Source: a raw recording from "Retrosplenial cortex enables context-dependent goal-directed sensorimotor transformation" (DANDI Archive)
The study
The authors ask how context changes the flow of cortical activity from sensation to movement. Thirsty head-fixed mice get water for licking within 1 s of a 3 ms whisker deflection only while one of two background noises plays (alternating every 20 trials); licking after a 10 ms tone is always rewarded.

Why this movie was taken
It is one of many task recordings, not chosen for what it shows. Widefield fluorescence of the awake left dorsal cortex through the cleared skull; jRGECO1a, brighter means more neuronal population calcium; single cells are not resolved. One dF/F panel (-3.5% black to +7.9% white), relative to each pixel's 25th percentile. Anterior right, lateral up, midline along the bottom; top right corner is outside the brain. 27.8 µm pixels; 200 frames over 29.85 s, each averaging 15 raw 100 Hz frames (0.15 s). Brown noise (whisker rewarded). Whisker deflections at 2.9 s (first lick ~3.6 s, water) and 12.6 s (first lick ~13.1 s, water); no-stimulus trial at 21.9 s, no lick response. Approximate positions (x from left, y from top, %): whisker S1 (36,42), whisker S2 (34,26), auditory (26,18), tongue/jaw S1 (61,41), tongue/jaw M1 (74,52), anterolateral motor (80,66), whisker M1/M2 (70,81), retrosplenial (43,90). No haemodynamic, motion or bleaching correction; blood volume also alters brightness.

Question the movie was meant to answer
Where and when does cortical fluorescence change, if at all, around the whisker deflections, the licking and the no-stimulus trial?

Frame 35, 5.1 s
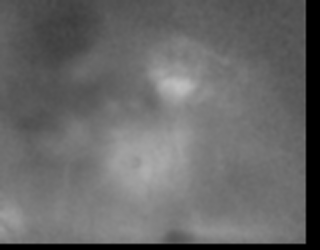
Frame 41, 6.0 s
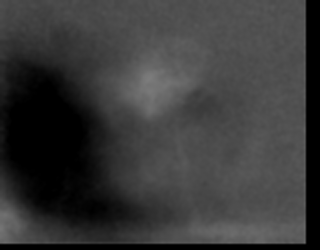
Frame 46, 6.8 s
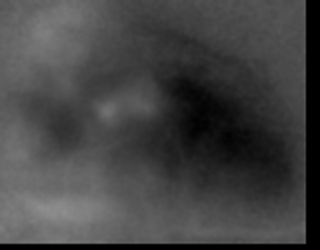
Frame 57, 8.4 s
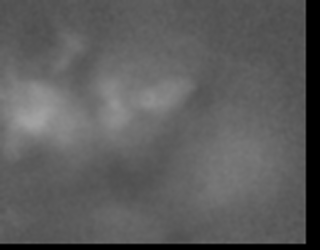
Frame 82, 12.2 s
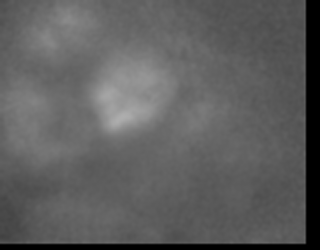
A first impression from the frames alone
One auditory-side site is low during licking and limb bouts but bright in idle periods. Seen: a rounded zone is low at 4.2-5.1 s, 13.5 s and 16.2-16.5 s, when mouth or limb cortex is active. Nearly the same site is bright at 9.0-9.3, 11.6-12.2 and 24.3-24.6 s, when limb cortex is quiet and no lick is recorded. Known: movement can suppress auditory cortex in mice. Inference: action may turn down the area carrying the context noise just after a choice, then release it while the mouse waits. The brown noise is continuous, so the sound alone should not time these swings. The low could also be blood volume or fluorescence falling after the 3.0 s rise.

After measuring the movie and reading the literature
Patch near hearing cortex dips around some licks
In one clip a 0.65 mm2 patch overlapping the probable hearing cortex flashes and then dims around two licks while most of the imaged cortex brightens, but across the clips it fell after only 3 of 6 licks and 13 of 32 bursts of limb-area activity, so it is not shown that action turns it down.

First, what failed. The claim that action turns this site down needs falls at licks and at limb activity in other clips, a calcium-independent control during licking, and a tone map in this mouse. The first came out against it: 3 of 6 scored licks and 13 of 32 limb-activity bursts in five calcium clips showed a fall, mean -0.06%, p 0.33. Raw correlation with limb cortex is positive in all five other clips. The other two cannot be run: the tdTomato clip has no usable lick, and neither PB174 clip has a tone.

What is seen is narrower. In the main clip a rounded zone of about 0.65 mm2 lies below the clip baseline after both licks, while limb and mouth cortex brighten, and nearly the same zone is bright in chosen quiet frames. Its course at both whisker trials is up, then down: +2.7% to -1.1%, and +2.2% to -1.0%. Six of 32 frames after those licks are below -0.85%, none of 168 elsewhere, though a shift test gives p 0.06. Both falls begin before the recorded first lick, so licking itself did not start them.

The low does not last. The site averages +0.57% at 14.2-15.6 s with limb cortex near its maximum, and the low at 16.2-16.5 s is mostly contrast with its surround. Quiet troughs reach -0.83%.

Relative to a surrounding ring, the site does fail to brighten with limb activity in five of five calcium clips, one of them not significantly, and not in tdTomato. But other positions along the upper edge give the same value, so this is not a property of auditory cortex.

Tone zones from two other mice lie 45% and 82% inside the dark zone; within them the dip in PB174 is weak. The auditory label is therefore inferred. Blood, motion and edge light are not excluded: the same disc in tdTomato swings as much, although as broad bands and not as an island. Baseline subtraction sets where zero lies, but not the rise and fall.

My best reading is a stimulus- or arousal-onset transient that falls back to about quiet level while the widespread licking signal continues elsewhere; spontaneous events make the quiet bright frames. The nearest paper, PMC5883328, shows auditory cortex depolarizing and then hyperpolarizing with arousal, and PMC6751373 shows that the sign of movement effects is disputed. The source passages I read do not describe this dip. What is left as new is small.

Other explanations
(a) Action-related suppression, including turning down the context noise (about 12%). For: main-clip licks p 0.012 (change), 0.028 (level); six licks p 0.035 (change); 5 of 6 limb bursts fall in the main clip, fraction of all frames 0.40. Against: six licks p 0.36 (level); 13 of 32 bursts, mean -0.06, p 0.33; raw limb correlation positive in 5 of 5 other clips (+0.27 to +0.73); falls begin before the lick. Site and tests were chosen after viewing; p values are uncorrected. No test of noise coding is possible here.
(b) Blood volume, motion or edge light (about 23%). For: the tdTomato disc has SD 1.24 and one-frame steps of 2.1 against 0.93 and 2.11 in the main clip, with drops as large (-3.83 vs -3.17); the zone meets the image edge; no correction. Against: tdTomato swings are broad edge bands, not a round island; its site-minus-surround SD is 0.34 against 0.49-0.67 in calcium clips. One control mouse, no licks tested in it.
(c) Chance alignment of spontaneous swings with two licks (about 15%). For: 32 frames show drops over 1% in the main clip and 32 in tdTomato; low-count p 0.06. Against: lowest 0.5% of pixels at both licks.

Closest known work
Nearest: PMC5883328 (opened, passages): voltage imaging, auditory cortex depolarized then hyperpolarized around running/pupil dilation; blood-volume signals uniformly negative with running, lag ~0.4 s and peak 1-2 s after a visual stimulus. Same: area (if ours is auditory) and up-then-down order. Differs: running, seconds, blood-controlled, many sessions. Left as new: only a possible extension to licking, with 3 of 6 licks.
PMC6751373 (opened, passages): movement lowers stimulus-related spiking but spontaneous rates rose 38%; reviews conflicting reports.
PMC13326863 (opened, passages): whisking excites some and suppresses other auditory neurons; locomotion, not whisking, reduces tone responses.
PMC10499203 (opened, passages): locomotion lowers net sound responses, with elevated ongoing activity.
PMC8285666 (opened, passages): whisker-lick task, widefield deactivation but in orofacial cortex; tdTomato control.
PMC13313688 (source, opened, passages): as above.

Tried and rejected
Global-signal regression: limb coupling -0.57 in the main clip but -0.58 in tdTomato, built in by the method. Site-minus-surround contrast: 23 of 32 bursts negative, mean -0.37, shift p < 0.001, but equal at other edge positions, so not specific. Tone zones of other mice as masks in PB174: +0.49 and +0.10 (PB175 zone), -0.06 and -0.44 (PB185 zone) after the licks: any dip lies lateral/posterior of the tone zones, which weakens the auditory label. Atlas disc (26,18)% sits beside a strip that brightens with licking. Frames below each clip's own 5th percentile after licks: 2 of 33 (rec_16213792) and 1 of 32 (rec_16213817), no excess. Rows 'other2 14.5' and 'other3 11.2' of a check used stand-in times, not licks. Processing: averaging 15 frames blurs onset by 0.15 s but cannot make a dip; subtracting each pixel's 25th percentile in this clip sets where zero lies, so 'below baseline' depends on the clip, though the rise and fall do not; the excerpt holds only two licks, chosen without averaging. Motion could not be measured well on dF/F frames.

